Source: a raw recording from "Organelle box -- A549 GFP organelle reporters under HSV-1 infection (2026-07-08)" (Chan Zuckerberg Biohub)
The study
Live A549 human lung adenocarcinoma cells, each well carrying one GFP-tagged organelle marker, are left uninfected or given mCherry-tagged herpes simplex virus 1 (HSV-1) at MOI 3 and imaged on a spinning-disk confocal. The collection allows organelles, nuclei and cell shape to be followed with and without virus.

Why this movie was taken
It is one of 32 infected fields with the PEX3 marker (wells B4, C4); 18 uninfected fields (A4, D4) are the control. Nobody chose it for what it shows, and it may be uneventful. Top left: GFP-PEX3 (peroxisomes), maximum projection that may not span the cells' whole depth. Top right: label-free phase, one plane. Bottom left: viral mCherry, which reports infected cells, one plane. Bottom right: Hoechst (DNA), one plane. Seven frames, at 0, 3, 6, 9, 12, 15 and 18 h after virus was added; 0.351 µm per pixel. Fluorescence is reduced in size, with fixed contrast and gamma 0.7; bright parts can saturate. Bleaching, drift and focus are uncorrected. Cells can move, divide or detach unseen between frames.

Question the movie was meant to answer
Do the peroxisome signal, cell shape, nuclei and viral mCherry change over 18 h after virus is added, and if so, when and in which cells?

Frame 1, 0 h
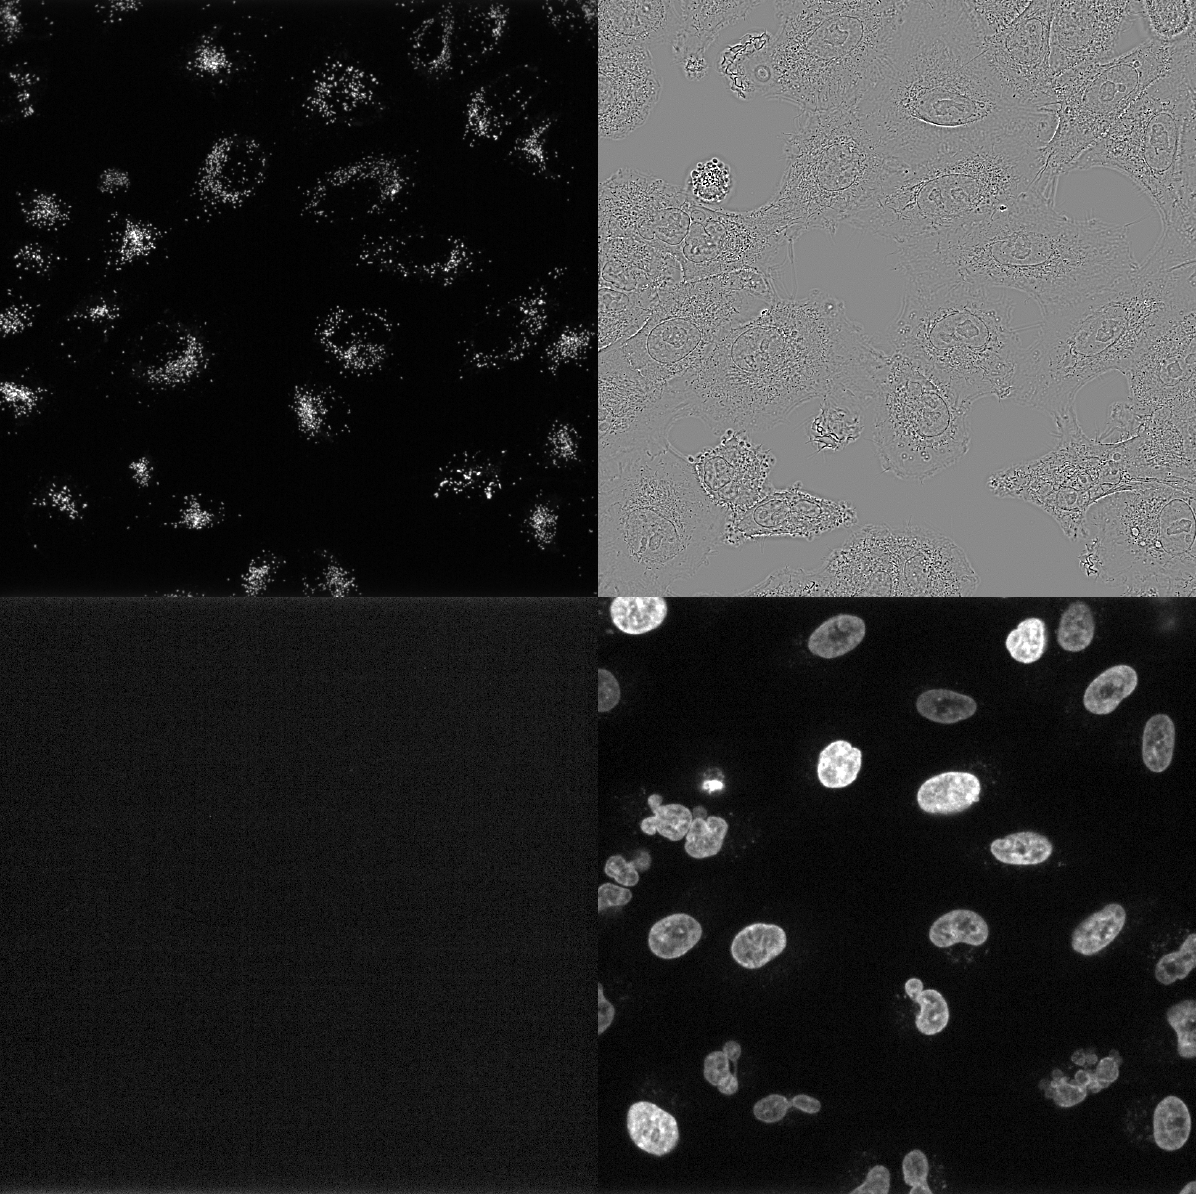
These A549 lung carcinoma cells are at their starting point, before any detectable viral gene expression: mCherry shows only background in every cell. PEX3 sits in the peroxisomal membrane, where it docks PEX19 carrying newly made membrane proteins, so GFP-PEX3 marks the organelles that oxidise very-long-chain fatty acids, break down peroxide and help signal antiviral defence through MAVS. Here it resolves into many separate puncta, gathered beside or around each nucleus and thinning toward the cell edge, consistent with peroxisomes held along a microtubule array.

HSV-1 delivers its DNA into the nucleus, and in other work its replication compartments push host chromatin to the rim, while viral proteins blunt peroxisomal MAVS signalling and infection can raise peroxisome number. The movie can test whether peroxisome abundance or layout shifts as mCherry appears.

Most cells are flat and spread, with smooth oval nuclei and textured chromatin. Several nuclei, however, are already lobed or broken into clustered micronuclei, probably from earlier faulty divisions or stress, and one rounded, granular cell with compact, bright DNA is probably dying. This damage predates visible infection, so later nuclear fragmentation or rounding cannot automatically be credited to the virus.

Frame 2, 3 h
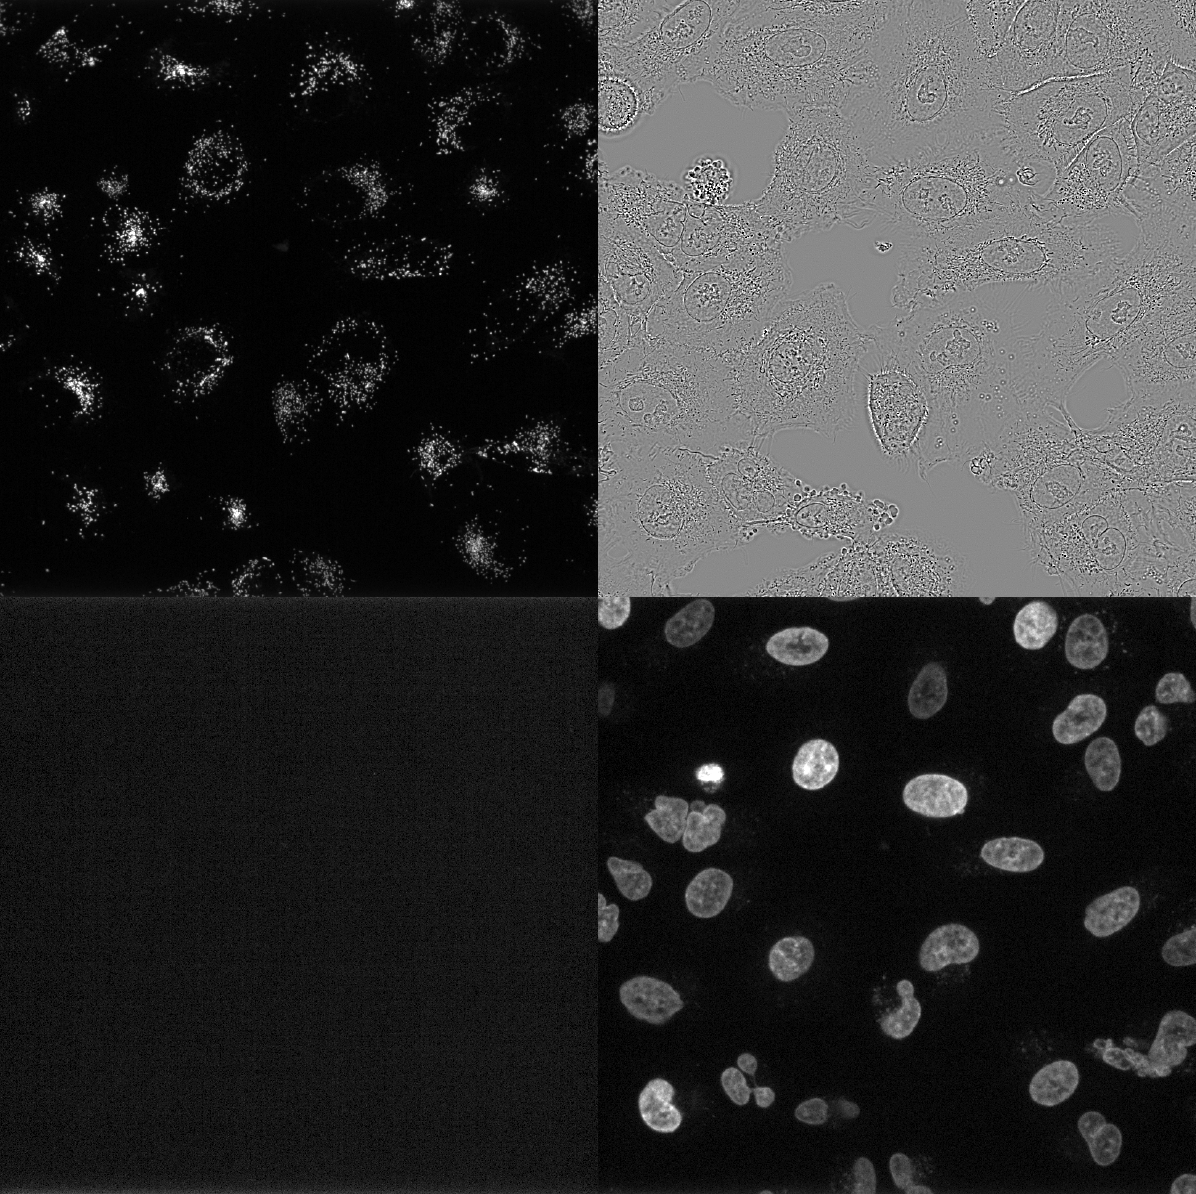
The cells are still without detectable viral mCherry at 3 h. This doesn't rule out entry: in other work HSV-1 genomes reach the nucleus and begin immediate-early transcription within this time, but the tagged protein must also accumulate and its fluorophore mature. Most nuclei keep textured chromatin, with no consistent push to the rim, and peroxisomes remain separate puncta beside or around them. Their clusters shift as cells move and reshape, with no shared change in abundance.

Individual cells remodel in opposite directions. One spread cell with a budded nucleus has drawn into a compact, thick body with spiny edges, probably retraction fibres, and its peroxisomes now lie within that smaller footprint. In the lower cluster, one cell blebs strongly while its ragged neighbour appears to have flattened, so contraction may be reversible. The three lobes of one abnormal nucleus have drawn apart but stay joined by thin DNA bridges, one of them already present at 0 h. Probably these changes reflect motility and prior stress; early viral effects can't be excluded. Weaker Hoechst in the nuclei is not viral: nuclei in uninfected wells dim by a similar amount over the same 3 h, through bleaching or dye loss.

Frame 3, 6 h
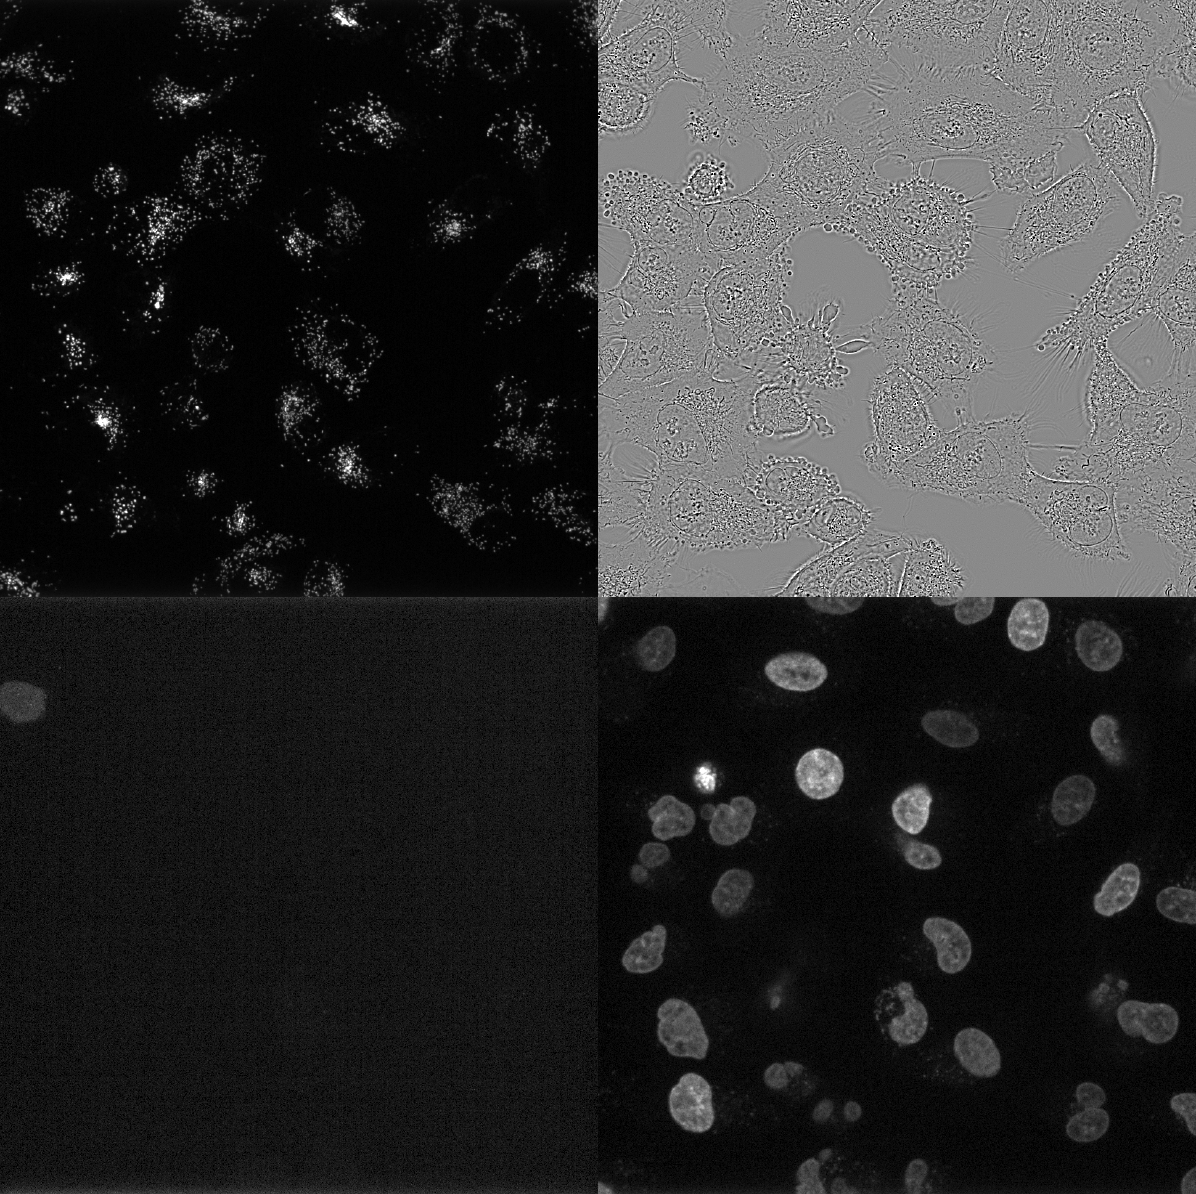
Viral mCherry now becomes detectable. One cell at the edge of the field is clearly positive, filled evenly, and three more sit only just above background: the contracted cell with the budded nucleus and two at the field's lower edge. The clear positive was already round at 3 h and the budded-nucleus cell already compact, so contraction preceded visible reporter expression. The signal probably marks early viral protein production, though autofluorescence in a stressed cell is possible for any single cell.

Meanwhile, many mCherry-negative cells have shifted toward contraction: they have narrowed, opened gaps between neighbours, left long retraction fibres and formed beaded, blebbing margins. Rising actomyosin tension with weakening adhesion would do this. Uninfected wells imaged the same way stay spread at 6 h, which argues against imaging damage and favours an early viral effect below the detection limit. One broad cell has been replaced by knobbly, rounded bodies, and its oval nucleus is gone from the focal plane; it may have lifted or moved.

Most other nuclei keep textured chromatin without a consistent push to the rim, while fragments beside the budded nucleus have become more conspicuous. Peroxisomes stay punctate, some drawn into tighter clusters as cells contract, without a clear rise in number.

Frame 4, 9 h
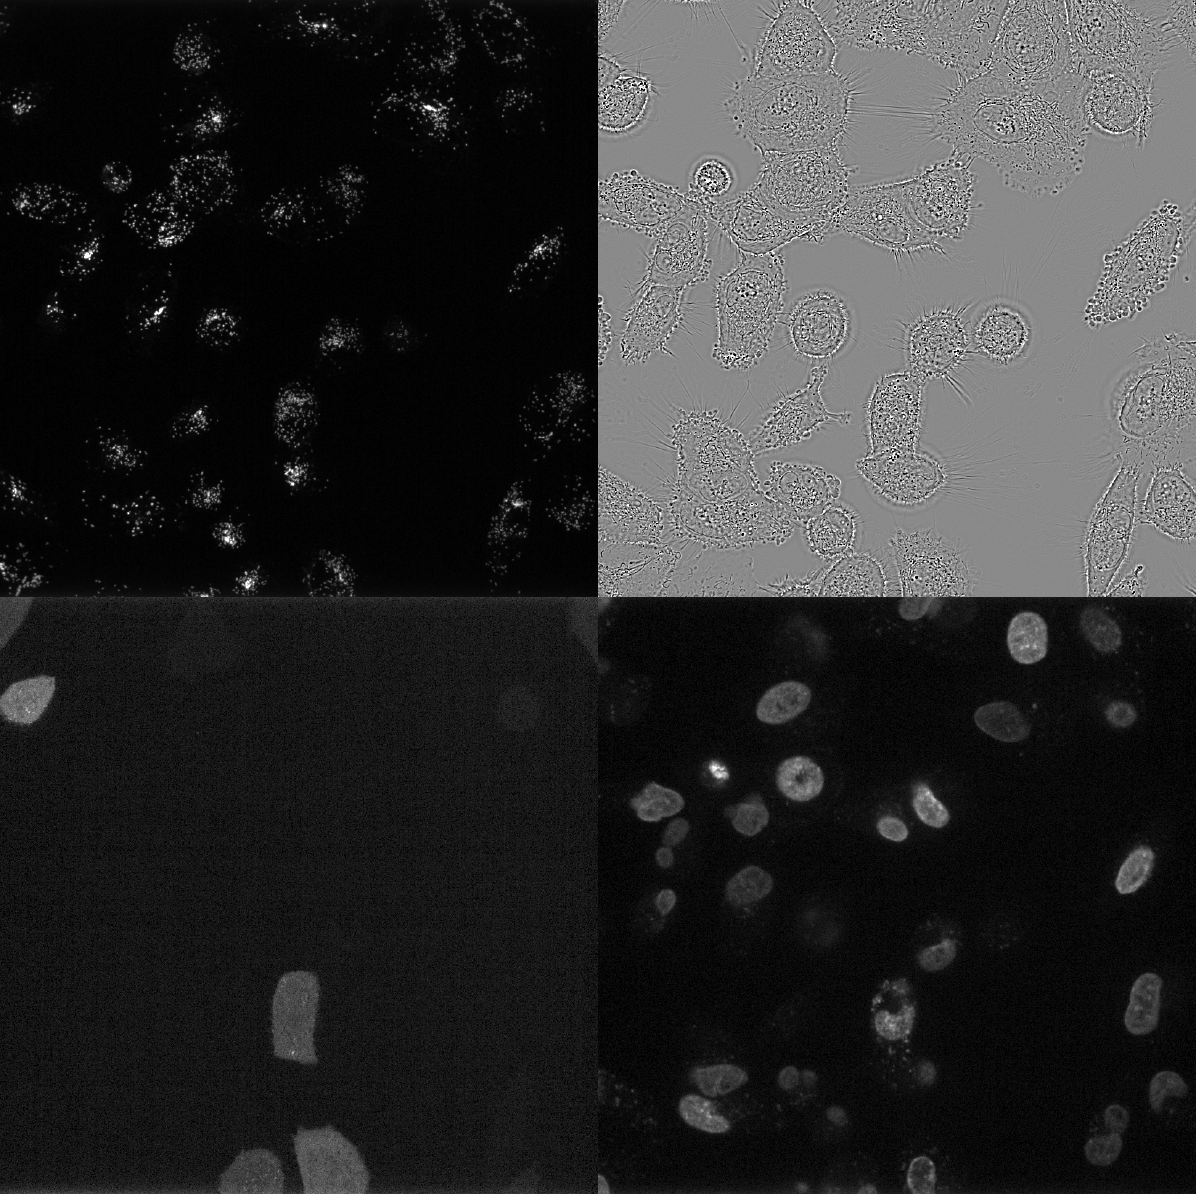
Viral gene expression is now spreading through a minority of cells. The first mCherry-positive cell has brightened about threefold, which favours viral expression over autofluorescence. The cell with the budded nucleus, two at the field's lower edge and two cut by its upper corners are clearly positive, and a few others, including a rounded cell with a small ring-like nucleus, are faintly so. This staggered onset probably reflects differences in viral dose and cell state.

Contraction is much broader than mCherry: many negative cells have pulled into narrow or rounded bodies, opening wide gaps crossed by retraction fibres. Cells cover about 63% of the field, down from 81% at 6 h, whereas uninfected fields keep or gain cover over the same hours. Most of the negative cells are therefore probably infected below detection, or responding to infection around them.

One negative cell's round nucleus now has a DNA-poor centre, perhaps a nucleolus or an early viral replication compartment. Fragmentation worsens in the budded nucleus, which was already budded before its mCherry appeared. Two rounded cells show only blurred DNA or specks, probably because they lifted out of the focal plane. Peroxisomes stay punctate and packed into smaller footprints. The field's total PEX3 signal has dropped by about 40% since 6 h, with none of that fall in uninfected wells; rounded cells rising beyond the imaged depth could explain part of it.

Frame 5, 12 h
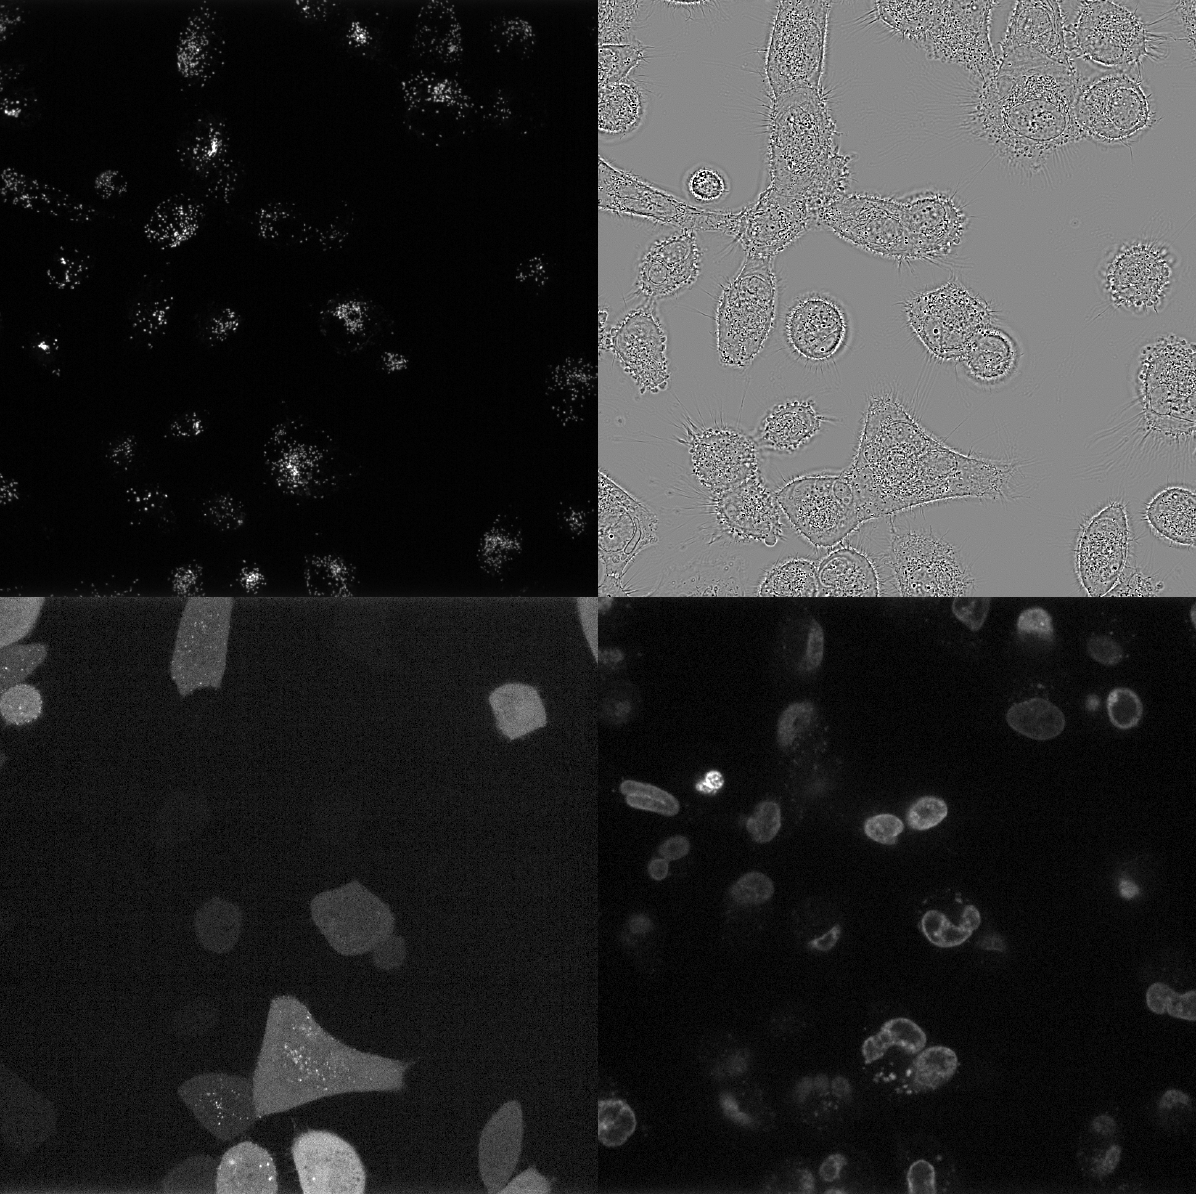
Viral gene expression has moved from a minority to many cells, and infected nuclei are now being reorganised. Earlier positives have brightened, while the round isolated cell and contracted pair near the centre have become mCherry-positive; some of the contraction seen at 9 h was therefore probably infection below detection. The larger cell of that pair is already spreading again. The rounded cell with the ring-like nucleus is now strongly positive, its DNA forming a thin rim around a dark interior. Several other positive cells have rimmed or crescent nuclei, as expected if viral replication compartments push chromatin outward (PMC6832731).

mCherry puncta beside some nuclei may be viral assembly sites or vesicles. The budded-nucleus cell has spread into a large triangle containing two main nuclear bodies and fragments; fusion with its neighbour is possible, but overlap isn't excluded. By contrast, an mCherry-negative elongated cell has rounded up, its DNA now small and blurred; infection below detection or stress would both fit.

Peroxisomes remain punctate. They redistribute with cell shape, clustering near the reshaped nuclei. The field's total PEX3 signal is now less than half its starting level while uninfected wells hold theirs, so peroxisome label is being lost or hidden, not gained.

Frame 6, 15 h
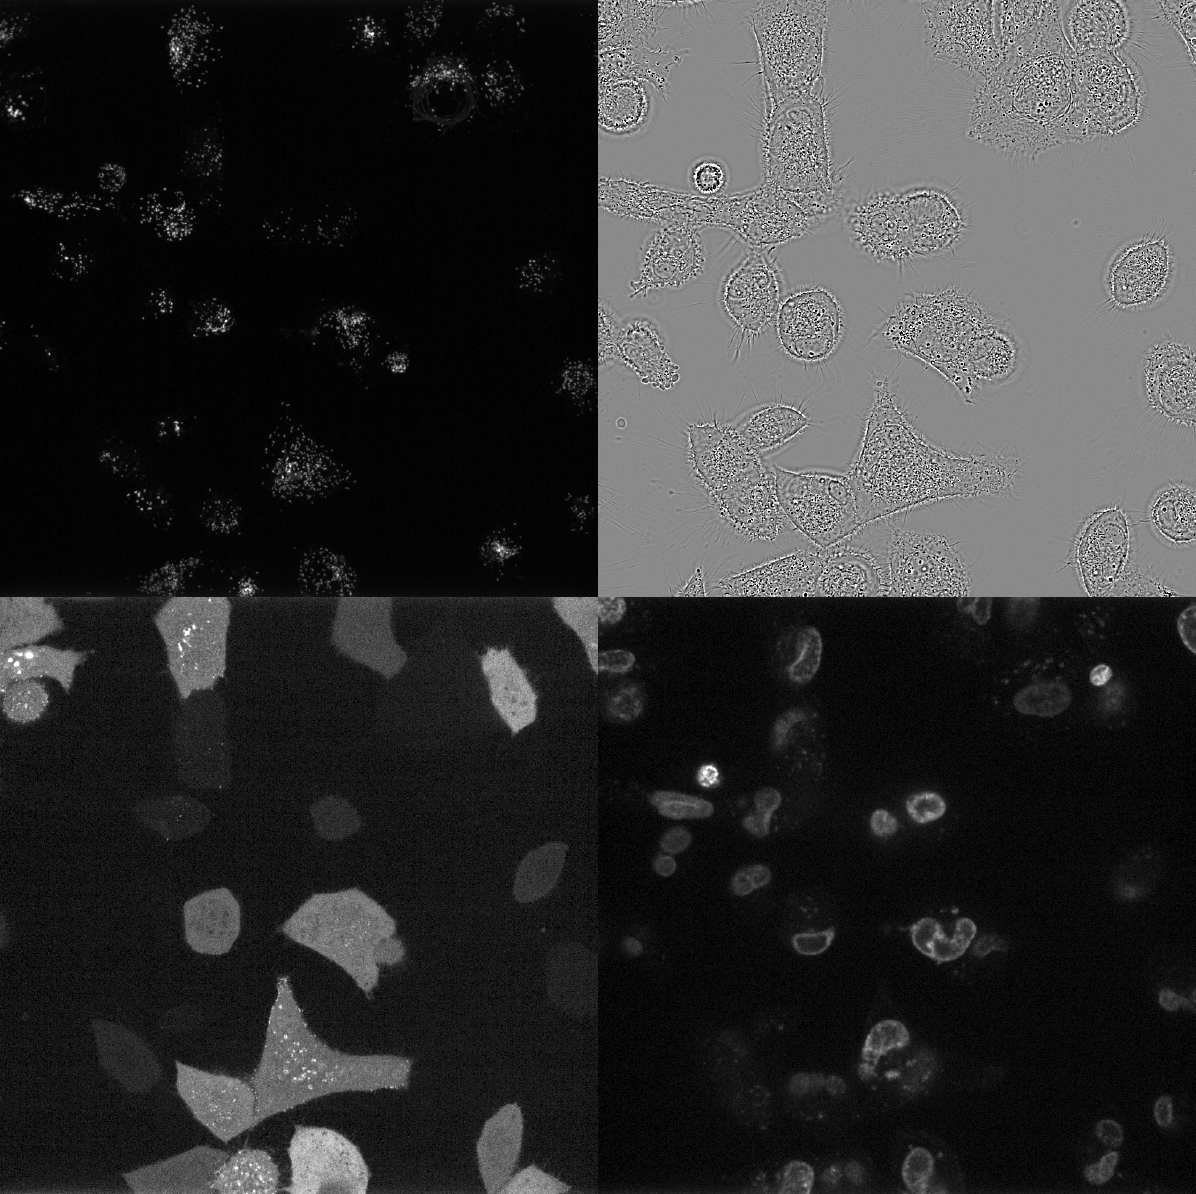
Viral gene expression is deepening in cells already infected and reaching late starters, and some brightly positive cells spread again and stay attached. The central pair and the isolated round cell have brightened strongly in mCherry; the pair's larger cell has flattened into an angular fan, while its smaller partner stays round against it. The cell I described at 12 h as mCherry-negative and rounded is now flatter and faintly positive, so its rounding probably reflected infection below detection.

Nuclear change accompanies expression: in one adjoining pair, the cell that was barely detectable at 12 h is clearly positive and has rimmed DNA around a dark centre, while its negative partner's nucleus is compact. The ring-like nucleus is no longer resolved; compact DNA near it could mean collapse or a different nucleus.

mCherry puncta have enlarged in several cells, reaching globules of about 4 µm in two upper cells, and now also line the triangular cell's margin, consistent with tagged product in vesicles and at the surface, though its identity is unknown. The isolated round cell shows small mCherry-free holes.

Peroxisomes disperse through the triangular cell. In one broad, barely mCherry-positive cell, PEX3 also labels a basket of fine, smooth filaments curving around the nucleus, with sharp puncta among them. Motion would have smeared the puncta too, so this is probably real: long tubular peroxisomes, or PEX3 on another membrane or a filament cage.

